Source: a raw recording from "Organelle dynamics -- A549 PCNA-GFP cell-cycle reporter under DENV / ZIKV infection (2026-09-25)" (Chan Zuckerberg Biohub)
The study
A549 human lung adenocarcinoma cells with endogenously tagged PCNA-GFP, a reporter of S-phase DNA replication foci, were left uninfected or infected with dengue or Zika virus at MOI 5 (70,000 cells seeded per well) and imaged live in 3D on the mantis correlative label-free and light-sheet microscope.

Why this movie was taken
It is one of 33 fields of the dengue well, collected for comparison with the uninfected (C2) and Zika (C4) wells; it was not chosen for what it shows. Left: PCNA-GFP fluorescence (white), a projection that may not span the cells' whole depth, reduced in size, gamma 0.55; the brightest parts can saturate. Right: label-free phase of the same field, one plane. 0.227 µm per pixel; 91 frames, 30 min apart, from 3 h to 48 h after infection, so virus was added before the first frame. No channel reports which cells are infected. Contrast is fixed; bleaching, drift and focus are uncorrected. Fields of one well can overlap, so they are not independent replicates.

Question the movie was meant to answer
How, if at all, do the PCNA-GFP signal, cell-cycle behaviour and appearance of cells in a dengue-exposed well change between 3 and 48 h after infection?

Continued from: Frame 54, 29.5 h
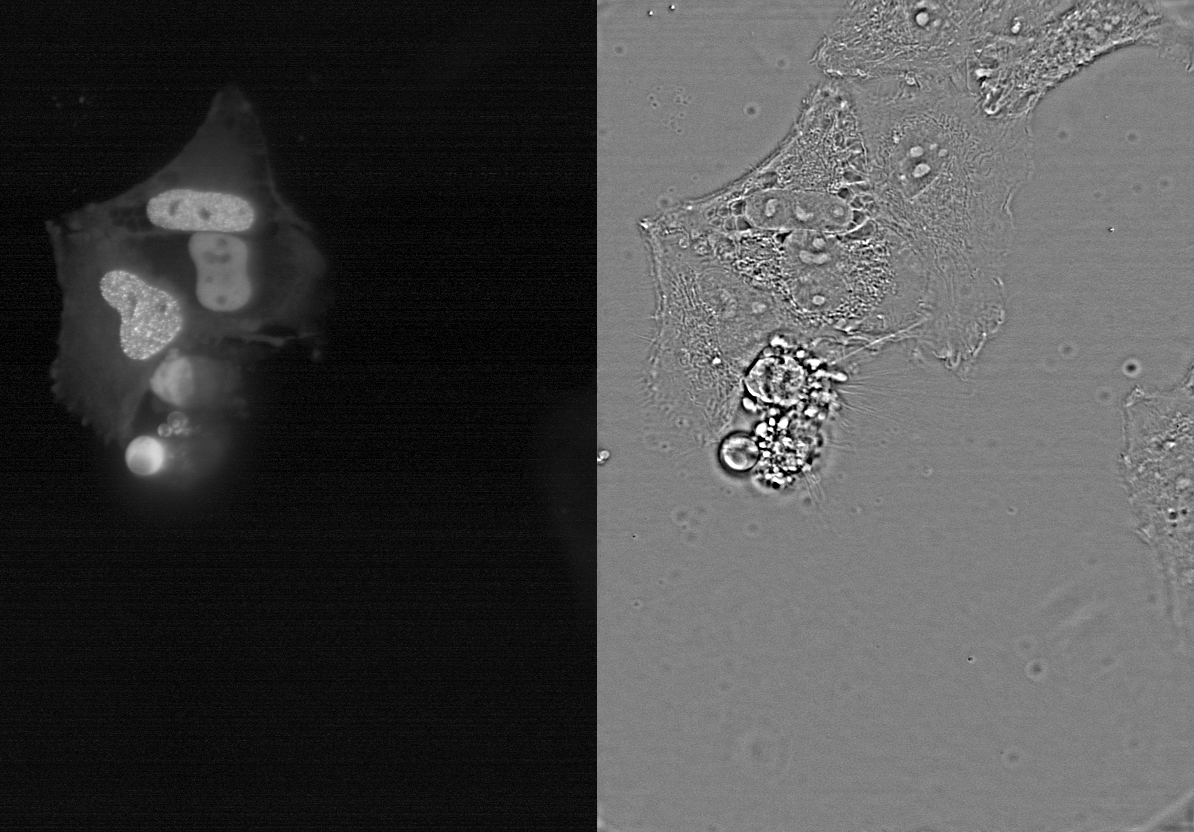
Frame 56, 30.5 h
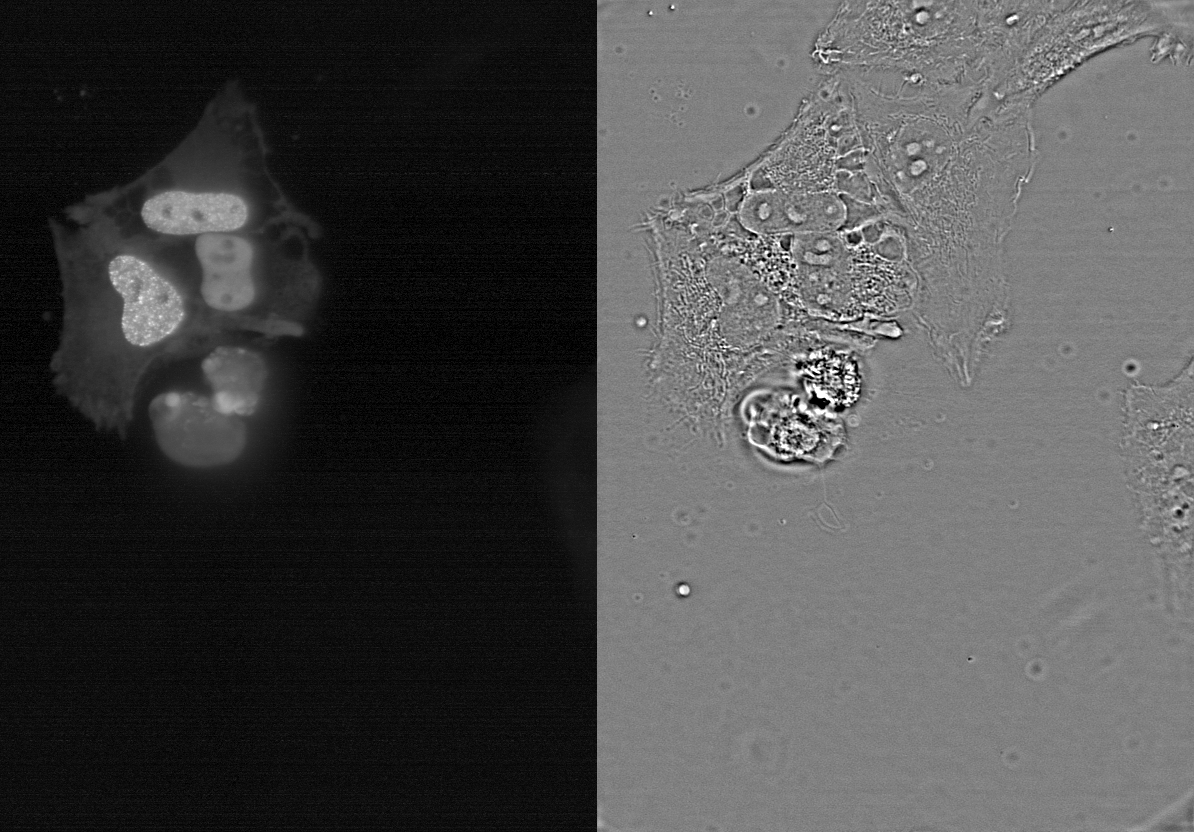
The second collapsed cell is now clearly dying, probably by apoptosis. Its shrunken nucleus is no longer distinct by 30.0 h, with PCNA in uneven patches. By 30.5 h the protein fills a compact, granular body that has not respread, so the cell goes from flat to corpse in roughly 90 minutes, like its neighbour.

The first corpse, stable for two hours, changes again. Its bright round body persists at 30.0 h but is gone by 30.5 h, while the granular mass balloons into large, clear blebs filled with dimmer PCNA. The round body's contents have probably mixed back into the swelling corpse, favouring a bleb over a condensed nucleus, although partial leakage is possible. Such swelling suggests progression toward secondary necrosis.

The surviving younger sister keeps a focus-free nucleus, but its perinuclear cytoplasm becomes increasingly foamy and a large PCNA-free vacuole appears near its free edge. Similar vacuoles beside the upper older nucleus enlarge. These could be macropinosomes or dilated ER. Stress, infection or uptake near dying cells could cause them. Both older sisters retain replication foci.

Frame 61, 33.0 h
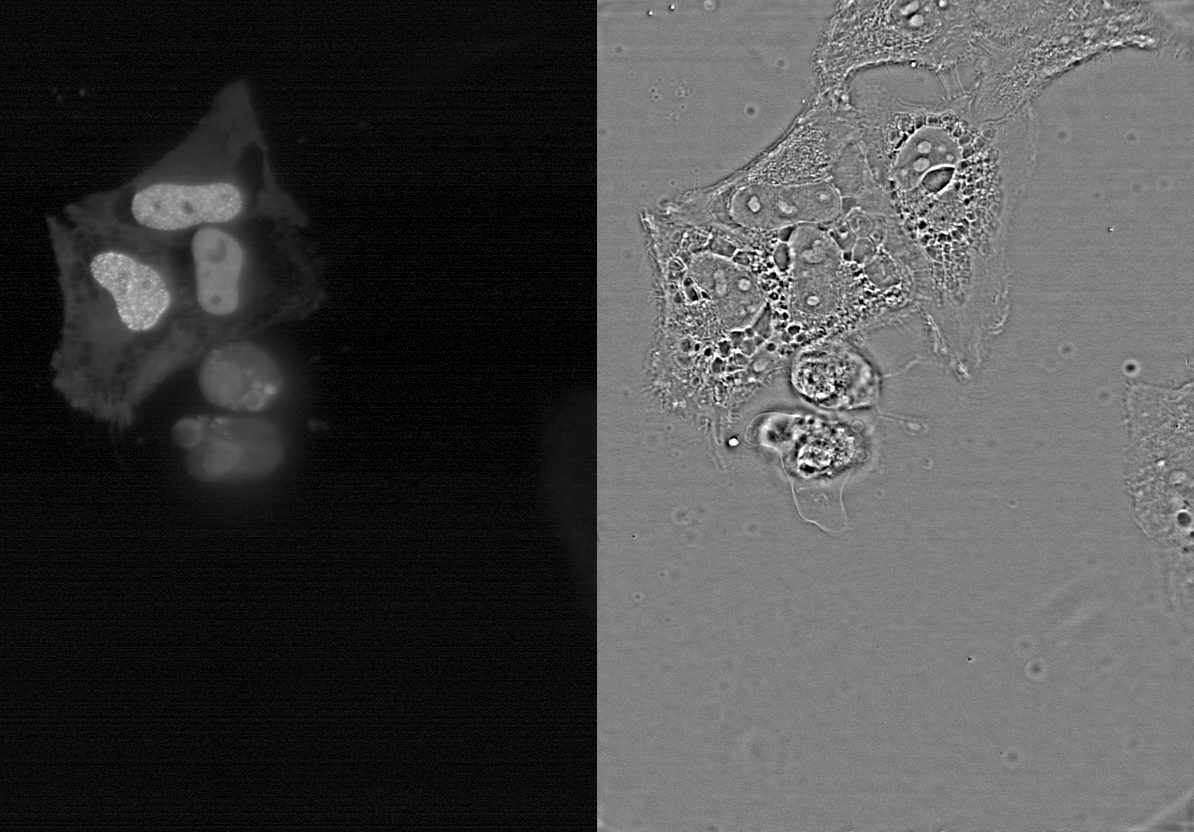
Vacuolation now spreads through several living cells. The younger survivor is foamy around its nucleus throughout. From 31.5 h the untagged neighbour packs clear vacuoles around its nucleus, and by 32.0 h a large one presses against or into the nuclear outline. The lower older sister follows, its cytoplasm foamy by 32.0 to 32.5 h with matching PCNA-free holes, so these are membrane-bound or lipid compartments that exclude cytosol. The upper older sister goes the other way, most of its vacuoles clearing by 33.0 h. Dengue triggers an ER stress response in A549 cells by 24 h [PMC2045667], and Zika causes ER-derived vacuoles in other cells [PMC6971992], so swollen ER would fit, but endosomal swelling, lipid or shared stress would look similar. This is suggestive, not proof of infection.

Both older sisters still replicate; the lower one's foci soften around 31.5 to 32.0 h, then sharpen, so focus may contribute. The younger survivor remains focus-free 19 h after birth, beyond the older pair's G1, suggesting delay or arrest; its upper nucleoli appear to merge.

The second corpse swells into a smoother oval. The first extrudes a thin membrane balloon as its PCNA dims, consistent with leakage and secondary necrosis.

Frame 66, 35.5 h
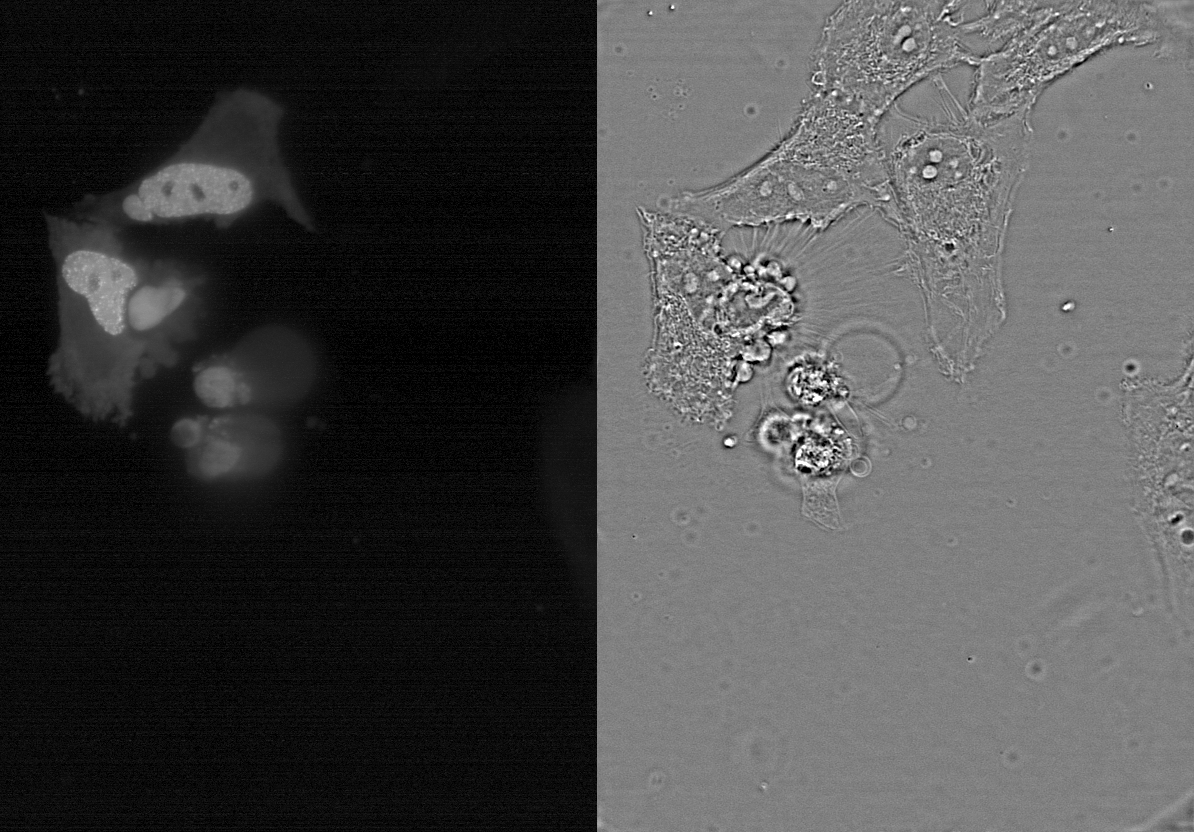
The surviving younger cell collapses, probably starting a third death. It is still spread and vacuolated at 35.0 h, but by 35.5 h it is a blebbing mass on long retraction fibres. PCNA stays in a shrunken, brighter nucleus without clear nucleoli. No foci were seen in the 21.5 h since its birth, so mitosis is unlikely; both younger sisters have now collapsed, apparently from G1. Four daughters in one uninfected field of this experiment entered S within about 6.5 to 8 h, so this pair was delayed or arrested.

Vacuolation proves reversible. The lower older sister's vacuoles and matching PCNA-free holes largely disappear by 35.0 h, and the untagged neighbour's clear by 35.5 h, while both stay spread. This weakens my 33.0 h suggestion of progressive flavivirus damage; transient osmotic or endosomal swelling fits better, though infection remains possible.

The upper older nucleus grows a PCNA-filled bud from 34.0 h, probably a herniation or attached lobe. Both older sisters keep foci 17 to 18.5 h after S entry. Four uninfected nuclei lost theirs after 13 to 14 h, a fifth not before 15.5 h, so replication here is probably slowed.

The second corpse inflates a PCNA-filled balloon by 34.5 h that enlarges and dims, consistent with dilution or leakage in secondary necrosis.

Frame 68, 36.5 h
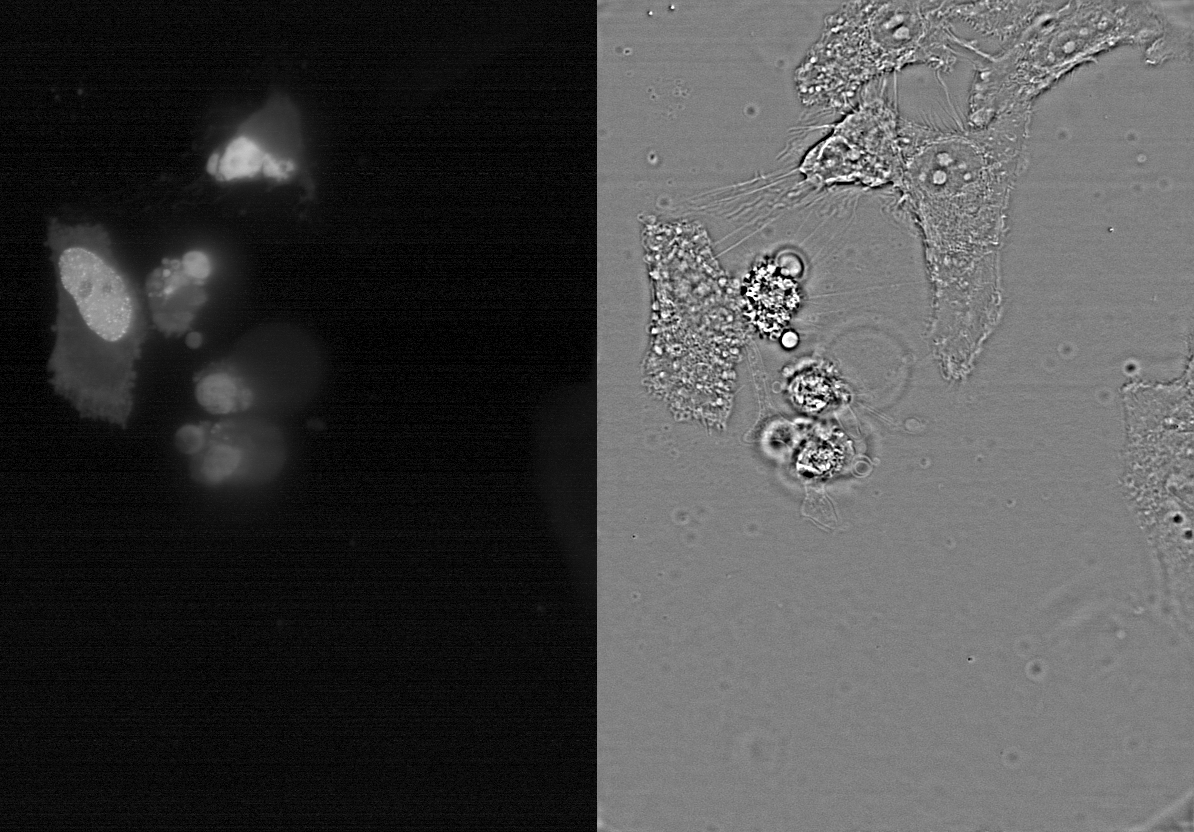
The upper older sister abruptly contracts, probably beginning a fourth death, though reversible detachment remains possible. By 36.0 h it has pulled back against its upper neighbours, leaving retraction fibres toward its sister. Its nucleus crumples into a compact, brighter body with side lobes and no resolvable foci, so the replication pattern is lost. PCNA remains nuclear and the cell does not round, which argues against normal mitosis. Unlike earlier collapses, it shows little blebbing and stays anchored through 36.5 h.

The younger cell's death is now clear. Its nucleus breaks into PCNA patches within a granular corpse by 36.0 h, then a PCNA-filled bleb stands out by 36.5 h.

The lower older nucleus loses its notch as that dying neighbour compacts, so pressure probably made this notch, though not necessarily the lobes it was born with. Its foci persist but weaken. Its cell becomes studded with bright round bodies; those bulging at the margin contain PCNA and are blebs, while the rest may be blebs or droplets. An untagged upper cell looks similar. Stress is spreading locally; dengue's role remains unproven.

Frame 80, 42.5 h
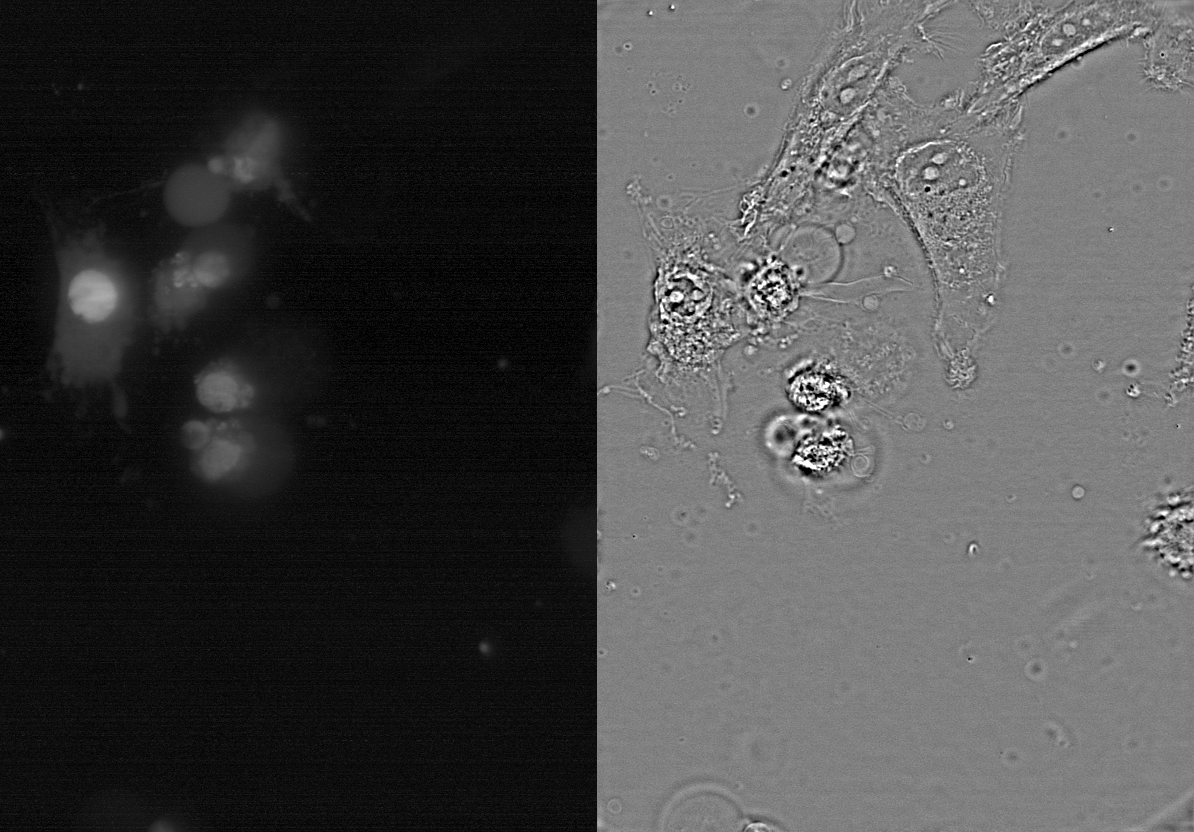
The last living tagged sister loses its replication pattern and then condenses, probably beginning to die as the fifth of the tagged cells followed here. Its PCNA foci fade steadily from 36.5 h and are gone by 38.0 h, about 21 h after S entry, so clamps have come off through completion or stalling. The nucleus keeps its size until 40.0 h. By 40.5 h it shrinks abruptly, from about 207 to 124 µm², and brightens, while the cell withdraws, leaving ragged processes. By 42.5 h it is round, about 94 µm², and its nucleoli have vanished. It retains PCNA, so its envelope has probably not failed, and the cell stays anchored rather than balling up like the earlier collapses.

The upper sister is clearly dying, excluding the reversible detachment left open at 36.5 h. Its nucleus rounds and releases PCNA by 38.5 h, while a PCNA-filled balloon grows, then stabilises.

An untagged upper cell extends past this corpse, so motility survives nearby. Its neighbour develops perinuclear vacuoles again. The right-edge cell, whose weak signal suggests it is tagged, rounds up abruptly by 42.0 h, through death or mitosis, and a PCNA-containing corpse with a balloon shows at the lower edge from 40.5 h. Spreading death is compatible with dengue, but shared stress remains possible.

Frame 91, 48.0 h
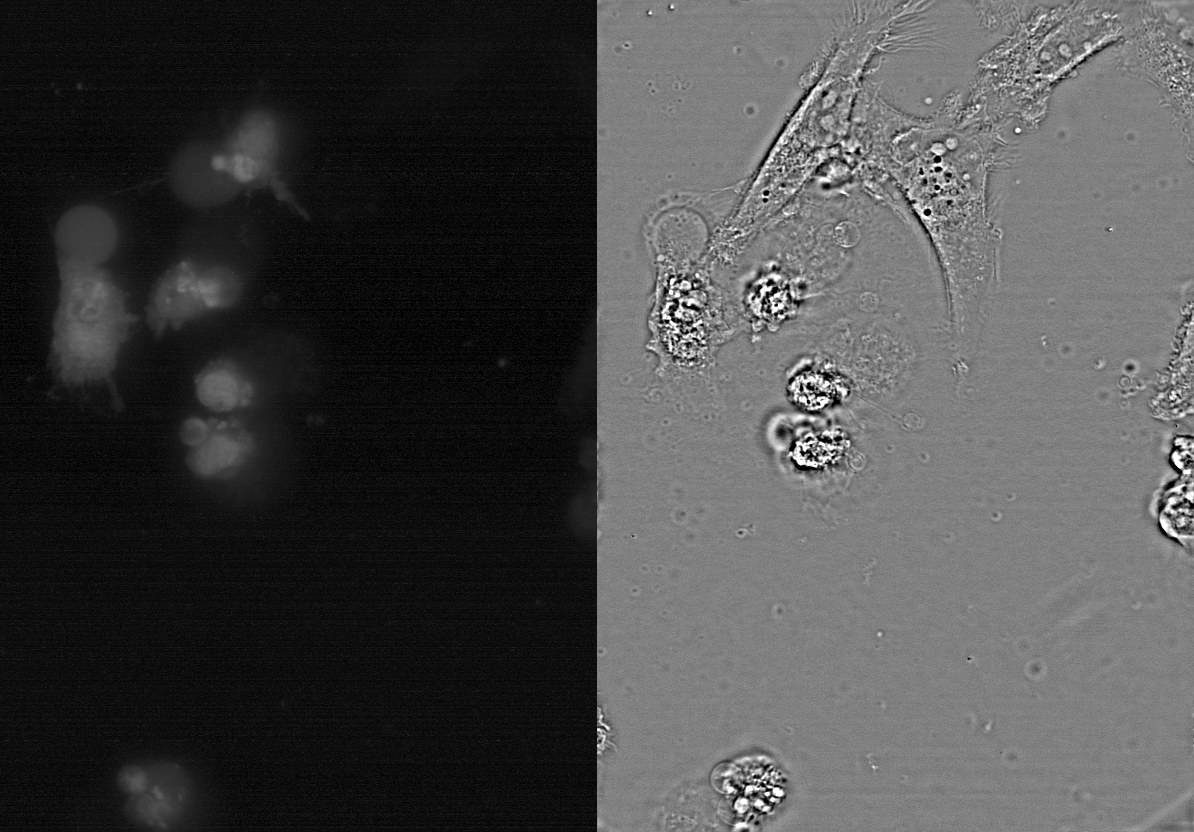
The last tagged sister is now dying, as I suspected at 42.5 h. By 43.5 h its round, bright nucleus has lost its PCNA, which fills the whole cell body and a new balloon at one end. The nuclear barrier has therefore failed abruptly. The cell does not round up, divide or respread over the next 4.5 h, arguing against mitosis. The balloon grows until about 45 h, then stabilises, and the retained PCNA suggests the plasma membrane has not fully ruptured. Beside a younger corpse, a balloon is no longer distinct by 48 h, probably deflated or burst.

The weakly tagged right-edge cell becomes compact, globular bodies without respreading, so death is likelier than division. The PCNA-containing corpse at the lower edge moves further into view by 48 h.

The untagged upper cells stay attached, though one gains perinuclear vacuoles and dark droplets. All five tagged cells followed here have died, none dividing after 14 h. In three uninfected fields of this experiment, tagged cells go on dividing late and show no comparable deaths. Photodamage alone is therefore an unlikely cause, and dengue exposure fits better, though infection is unmarked and the uninfected fields are denser.

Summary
PCNA clamps load at replication sites in S phase and return to a diffuse pool when unloaded, so they report each A549 cell's cycle stage. Early on, the tagged cells cycle: one finishes replication at about 4 h and divides by 6 h; another completes S phase by 12.5 h and divides by 14 h. The older daughters enter S at 17.0 and 18.5 h, after roughly 9 to 12 h in G1. The younger daughters never show foci.

A third cell enters S by 4.5 h but never divides. Its foci fade and return twice, fade again, and it draws in from 24 h before collapsing at 27.5 h. The younger daughters collapse at 29.5 and 35.5 h and the upper older sister at 36.0 h; the lower one loses its foci by 38.0 h and condenses from 40.5 h. Collapsing cells first keep PCNA in shrunken nuclei; it then spreads through corpses and balloons. All five are dead or dying by 43.5 h, apoptosis with secondary necrosis being likeliest. Untagged upper cells remain attached at 48 h.

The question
The movie answers partly. It shows what changed, but cannot show that these cells were infected. Division and S entry continue early (4.5 to 18.5 h), so exposure did not impose an immediate block. Later, S phase is long or interrupted (frames 18.0 to 38.0 h), the younger pair stays in apparent G1 for 15 to 21 h, and no tagged cell followed here divides after 14 h. Vacuoles appear by 29 h, partly reverse, and recur. Death spreads from 27.5 h; the 30.5 and 48.0 h frames show it best. In uninfected fields of the same experiment, four nuclei completed S in 13 to 14 h, four daughters spent about 6.5 to 8 h in G1, and tagged cells kept dividing late without comparable deaths. A second dengue field and one Zika field also accumulate corpses. The contrast fits a virus effect, but few related cells were followed, this field is sparser than the controls, and only a few fields were compared. Dark perinuclear droplets occur in uninfected cells too.

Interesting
1. Replication appears to stall and resume. One nucleus loses most foci at 12.0 to 13.5 h and again at 18.0 to 22.0 h, reloading them each time while neighbouring nuclei stay sharp; the older sisters still hold foci 17 to 20 h after S entry. This suggests replication stress, though repair or re-replication could contribute. Moderate confidence. Test with EdU pulses, γH2AX and DNA content, alongside viral staining.

2. The tagged cells die while untagged upper cells survive, one having divided by 22.5 h. This contrast is local: in another dengue field untagged cells die too and some tagged ones are intact at 48 h. Since uninfected tagged cells thrive, GFP phototoxicity alone is unlikely; unequal infection, lineage or light acting on infected cells remain. Test by endpoint NS3 or E staining, reduced light dose, and unimaged wells.

3. Corpses inflate smooth balloons that keep PCNA for hours, so their membranes initially hold large proteins. This fits secondary necrosis, but a lytic programme such as pyroptosis is possible. The balloons are certain, the pathway is not. Test with live caspase-3 and membrane-impermeant dye reporters, plus caspase or gasdermin inhibition.

